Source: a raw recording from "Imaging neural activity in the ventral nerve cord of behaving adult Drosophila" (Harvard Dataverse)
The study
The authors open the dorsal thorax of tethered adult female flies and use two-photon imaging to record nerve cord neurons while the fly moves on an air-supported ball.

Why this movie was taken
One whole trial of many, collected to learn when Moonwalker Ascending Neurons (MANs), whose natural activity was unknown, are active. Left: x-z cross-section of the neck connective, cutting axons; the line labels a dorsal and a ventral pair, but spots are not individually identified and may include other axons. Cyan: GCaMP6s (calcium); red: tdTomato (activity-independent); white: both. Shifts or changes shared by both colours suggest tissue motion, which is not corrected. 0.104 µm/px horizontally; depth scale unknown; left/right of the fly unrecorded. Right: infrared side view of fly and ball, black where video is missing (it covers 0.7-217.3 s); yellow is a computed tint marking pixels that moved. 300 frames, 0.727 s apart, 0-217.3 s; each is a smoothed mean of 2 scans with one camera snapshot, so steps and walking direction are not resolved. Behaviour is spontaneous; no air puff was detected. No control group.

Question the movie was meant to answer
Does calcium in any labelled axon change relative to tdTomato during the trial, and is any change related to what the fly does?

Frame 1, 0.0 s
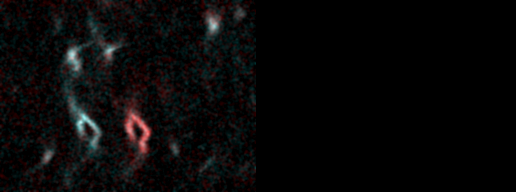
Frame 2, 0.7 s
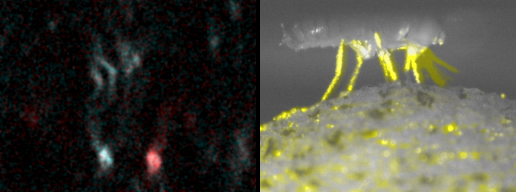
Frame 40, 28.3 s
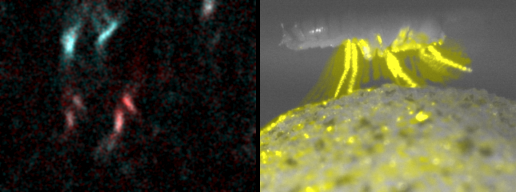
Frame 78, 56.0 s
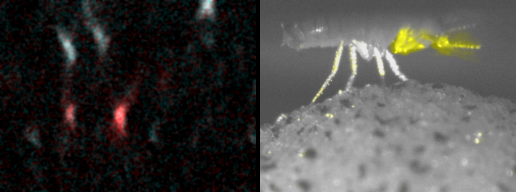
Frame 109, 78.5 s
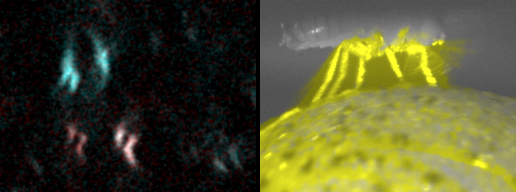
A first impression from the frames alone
The upper pair seems to fall nearly silent during unbroken movement and recovers as movement becomes broken. Seen: from 39 to 43.6 s both upper axons fall to tdTomato dominance while the legs and ball keep moving, then regain GCaMP6s by 45.1 s as ball movement becomes slower and broken. Similar falls occur at 86.5-90.1 s and by 128.7 s, the latter recovering by 130.9 s as the ball slows. Inference: the first fall takes about as long as the decays after full stops, so firing probably dropped close to its resting level rather than easing slightly. The neurons may then report starts, corrections, direction changes or mismatch between intended and actual ball movement, not walking itself. This could reconcile the exceptions with the general link to bouts.

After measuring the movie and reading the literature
A rare quiet spell in ascending neurons during walking
In a tethered fly, two nerve fibres thought to be Moonwalker Ascending Neurons, which run from the nerve cord to the brain, fell nearly quiet once while the legs and ball kept moving, which fits earlier reports, not tested directly here, that these cells respond more to pushing on the ball than to walking itself.

Moonwalker ascending neurons run from the nerve cord to the brain. In this trial the upper axon pair, taken to be the dorsal neurons, is usually bright while the fly moves and dim when it stops. The question is whether it can fall quiet while movement goes on.

It did so nearly completely once. Between 38.5 and 43.6 s the GCaMP/tdTomato ratio fell from 2.14 to 0.44, close to rest, while ball and legs kept moving; it recovered by 45.8 s. tdTomato stayed level, the lower pair did not fall, and other ways of measuring gave the same trace, so leaving the plane is unlikely. The two other named episodes fell only to about 0.9. Of 15 long unbroken runs in this movie, 1 went near rest, 2 fell from high to low, and 8 ended high. The first fall decays about as fast as the slower falls after full stops; its exact time depends on the assumed floor. Input probably fell strongly, but silence is not proved.

Other flies show the same dissociation unevenly. Falls from high to low during nonstop movement occur in 7 of 46 long runs over four flies, none in fly 2. Sustained low calcium occurs in 19 of 46, of which 17 come from flies 1 and 5. Calcium still correlates with ball movement in every movie. Movement is therefore not sufficient for activity, but the two are linked.

The proposal that the pair signals starts, corrections or broken movement was not supported. Drive was nominally higher in broken movement in three flies, none significantly, and lower in the fourth. Starts are blurred by slow indicator rise; direction changes and mismatch cannot be seen here.

Our preferred explanation also lacks its key test: pushes and walking direction cannot be labelled at one snapshot per 0.727 s. It rests on the source paper, where dMAN events accompany pushing down with all six legs, and on a later paper reporting that these neurons encode pushing and backward walking more prominently than forward walking. A stretch of walking without pushes would look like this. We put it at about 0.6.

One loose end: in two of four flies, estimated drive rises with abdominal movement even within unbroken ball movement. This was noticed afterwards, is absent in the main movie, and may be a by-product of pushing. Scoring pushes, abdomen and direction in the 30 fps video would decide. What remains as new is an illustration of known coding.

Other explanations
(1) Starts, corrections, direction changes or mismatch. For: recovery at frames 62-64 coincides with broken ball movement, and drive is nominally higher in broken than unbroken movement in 3 of 4 movies (main 0.274 vs 0.226, p 0.115; fly1 0.158 vs 0.108, p 0.069; fly5 0.148 vs 0.108, p 0.287). None is significant, and fly2 is reversed (0.154 vs 0.254; no shift of 261 as large). Drive in the first two moving frames is lower than later in all four, but slow GCaMP6s rise could cause that, so starts are not excluded. Direction changes and mismatch are untestable here. About 0.15. (2) Walking direction: active frames include backward walking, falls are forward walking. For: PMC10076225. Untestable here. About 0.13. (3) Graded speed or leg force really fell. Ball fraction 1.00 and tint similar in falls and highs (0.46 vs 0.42-0.48), but tint saturates, so only a large slowing is excluded. About 0.08. (4) Slow change of state or arousal in which calcium follows movement loosely. Not tested. About 0.03. (5) Focus, motion or mask artefact: level tdTomato, unaffected lower pair, mask-independent trace. About 0.01.

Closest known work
Nearest opened: PMC10076225 (passages): MANs show 'a more prominent expected encoding of pushing and backward walking as well as weaker encoding of forward walking', which 'often co-occurs with pushing'. Same: walking alone is a weak driver. Differs: averages, not single lapses. PMC6197219 (passages): same data; dMAN events linked to pushing; silence in walking not singled out. PMC11446846 (passages): other ascending neurons (BRK) correlate with 'ball-pushing', probably special to the tethered fly. PMC7710706 (passages): MDN targets; no MAN activity in passages found. PMC10168698 (abstract only): brain-wide activity with walking. What is left as new: only the single-episode illustration and its counts.

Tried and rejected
Ball blur, tint strength and ball-edge height as proxies for speed or pushing: no consistent relation with ratio or drive; edge change correlated with drive in fly2 (up to 0.35) and at one lag in main (0.18), not in fly1 or clearly in fly5. Change in ball fraction as a marker of starts and stops: small, at most 0.18 in size at any lag and inconsistent. Movement map predicting drive within unbroken frames: above a shifted null in all four (r 0.16, 0.05, 0.53, 0.49; p 0.022, 0.033, 0.011, 0.011) but near zero in fly1 and no single leg posture visible. Processing as a cause: gamma, fixed contrast and median background affect the exact depth and decay time, and smoothing of 2 scans cannot create a fall over 7 frames; alternative masks and floors kept the fall but not a precise time constant.

